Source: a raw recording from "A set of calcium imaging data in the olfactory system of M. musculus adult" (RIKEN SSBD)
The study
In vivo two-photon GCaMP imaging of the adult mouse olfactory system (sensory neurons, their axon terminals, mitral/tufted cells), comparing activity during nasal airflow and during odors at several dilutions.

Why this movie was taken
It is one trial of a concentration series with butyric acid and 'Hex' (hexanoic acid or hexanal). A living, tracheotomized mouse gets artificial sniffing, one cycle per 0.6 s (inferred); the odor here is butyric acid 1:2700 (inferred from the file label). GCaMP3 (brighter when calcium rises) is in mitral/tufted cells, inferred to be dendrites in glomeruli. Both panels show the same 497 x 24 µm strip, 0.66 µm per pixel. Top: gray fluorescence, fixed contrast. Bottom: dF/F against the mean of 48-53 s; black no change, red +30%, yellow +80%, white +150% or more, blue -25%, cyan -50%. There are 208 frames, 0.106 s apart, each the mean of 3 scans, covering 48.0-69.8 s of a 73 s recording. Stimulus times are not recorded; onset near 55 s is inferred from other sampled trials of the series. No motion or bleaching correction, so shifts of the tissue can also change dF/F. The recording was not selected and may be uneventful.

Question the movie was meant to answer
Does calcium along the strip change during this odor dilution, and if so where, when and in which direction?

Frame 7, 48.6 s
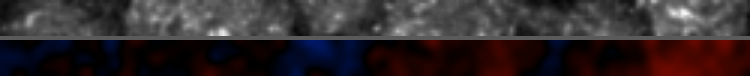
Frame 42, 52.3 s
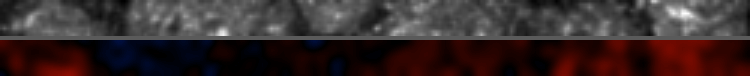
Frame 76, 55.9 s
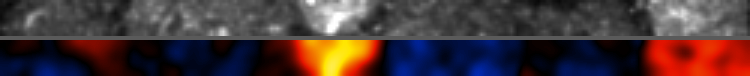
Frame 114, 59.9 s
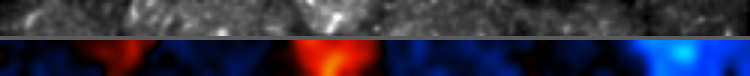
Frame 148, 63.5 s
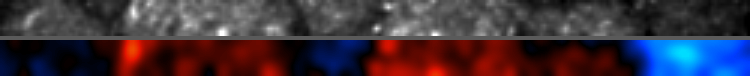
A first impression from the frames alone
The branches brightest at rest gain least and drop below baseline first, which suggests high tonic calcium. Seen: at 55.9-56.0 s the core is a near-baseline hole while the surrounding tuft is still clearly raised. By 56.6 s the core is well below baseline while the surround is only slightly low, and the branches later almost vanish from the fluorescence image. This revises Note 0, which read them as branches with more indicator. Inference: much of their resting brightness came from ongoing calcium, probably in one or a few strongly firing cells that were already closer to their ceiling and lost their drive or entered block first. A bright baseline also makes a given added signal look smaller as dF/F, but that alone does not explain why the branches disappear.

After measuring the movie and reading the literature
Bright branches rest higher, but don't collapse first
In one smell-processing unit of one mouse, in 3 of 3 butyric acid trials, the branches brightest at rest started about halfway up their own brightness range while neighbours started about a third of the way up, and all then dimmed nearly together, so the bright ones crossed their resting level early without clearly collapsing first.

Two parts of the claim do not hold as written. In displayed dF/F, the brightest sixth of tuft pixels gains 45% and the dimmest sixth 42%, so the brightest do not gain least. And in 0 of 3 butyric trials does the core have the earliest half-decay: it follows the left patch by 0.06-0.08 s and precedes the others by 0.02-0.13 s, about one frame.

The picture itself is real. A near-baseline hole appears at 56.0 s inside a raised tuft, then turns negative. The firm result is that core baseline sits higher between floor and peak in 3 of 3 butyric trials, about 0.5 against 0.32-0.42 (never-clipped raw pixels agree). A structure starting nearer the top gains less relative to its total range and crosses its resting level earlier, even when all structures fall together. The crossing is first in the core in 3 of 3 trials, but its lead over the left patch is unresolved.

At matched surround brightness the core is brighter before odor than during decline, 12 of 12 cycles in each butyric trial. This is graded, not unique: left shows it against right and lower. Neither Hex trial collapses; Hex 1:900 has a small same-sided shift after odor.

The inferred reading is that the core combines more label with more resting calcium, and butyric acid raises weaker surroundings more before the tuft dims. At the noise-based zero, core/surround contrast falls from 2.33 at rest to 1.61 at the floor. A slightly higher true zero nearly removes the difference, so more indicator alone remains plausible. A ceiling is also not excluded: core gains less with Hex at some zeros. Firing, drive and block were not measured. One small spot does not follow the shared fall.

Processing matters. Unsubtracted offset changes gain and fall, the 4 um blur shapes the hole, gray clipping trims the peak, and three-scan averaging limits timing to about 0.1 s. None explains the repeated baseline position in unclipped pixels, although raw detector saturation could inflate it. The excerpt omits the first 48 s and the return to baseline; lateral drift is small and axial motion untested.

The nearest opened paper, PMC6597857, reports diverse sister cells and baseline-dependent suppression. What is left as new is the comparison of dendritic zones within one tuft, in one mouse. The source paper was not found. A red marker and the recorded offset would decide.

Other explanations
1. More indicator or dendrite in the core plus odor recruitment elsewhere, no special resting calcium: about 30%. For: bright pattern persists at the floor, and fractional falls become near-equal if true zero is near L=+0.03. Against: at the noise-based zero the core falls more.
2. Ceiling, in indicator or detector: about 12% as main cause. For: core gains less with Hex too after offset subtraction (Hex 1:100, +35 vs +47% at L=0; +28 vs +30% at L=-0.10), and its fractional sniff modulation is lower in raw display values (0.14-0.16 vs 0.16-0.19). Against: it still brightens with Hex, and peak saturation cannot cause the unclipped fall. It could raise the core's apparent baseline position.
3. Earlier loss of drive or block in core cells: about 6%. For: the core half-decays slightly before right and lower (3 of 3). Against: later than left (3 of 3).
4. Display arithmetic, clipping, blur, or axial motion alone: about 2%. The 4 um blur sets the hole's apparent size and offset changes its depth, but baseline position repeats in raw never-clipped pixels.
The cause of the whole-tuft collapse was not tested.

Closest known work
Nearest: PMC6597857 (passages opened). Same: sister tufted cells of one glomerulus have different dynamics, and detecting suppression depends on baseline activity. Differs: GCaMP6f somata; no bright dendritic core compared with its surround through a shared collapse.
PMC13116878 (passages opened). Same: resting glomerular calcium depends on spiking. Differs: compares glomeruli and finds activity rather similar within one, mild evidence against a special core.
PMC5890244 (passages opened): sister M/T cells share an early transient to the strongest ligand, then diverge; electrophysiology.
PMC11908152 (passages opened): suppression and non-monotonic responses of whole M/T glomeruli.
PMC6175855 (passages opened): sparse mitral responses to single-glomerulus stimulation; no bright-core loss in passages read.
Left as new, if real: different resting positions of dendritic zones within one tuft during one response.

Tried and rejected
Separate early core collapse: not supported (0 of 3 trials earliest). Core-only hysteresis: withdrawn, because left shows it against right and lower. Complete absence in Hex: narrowed, because Hex 1:900 shows a 5-8% post-odor shift. Middle-tuft control (brighter pixels gain more with butyric acid, rho 0.41-0.73 over assumed zeros in this movie): a weaker control than it looks, because offset and dim edges can favour bright pixels; it was itself negative in Hex (rho -0.79 to -0.91). Ceiling at rest: not excluded. Drift: lateral shift measured after a first attempt stopped on a library error; axial motion cannot be measured. Detector zero: noise intercepts varied from -0.03 to -0.13 across movies and fits. A spot at x 722-732 stays near baseline at 57.5-61 s and dims later, in 3 of 3 butyric trials: part of the tuft does not follow the shared fall.

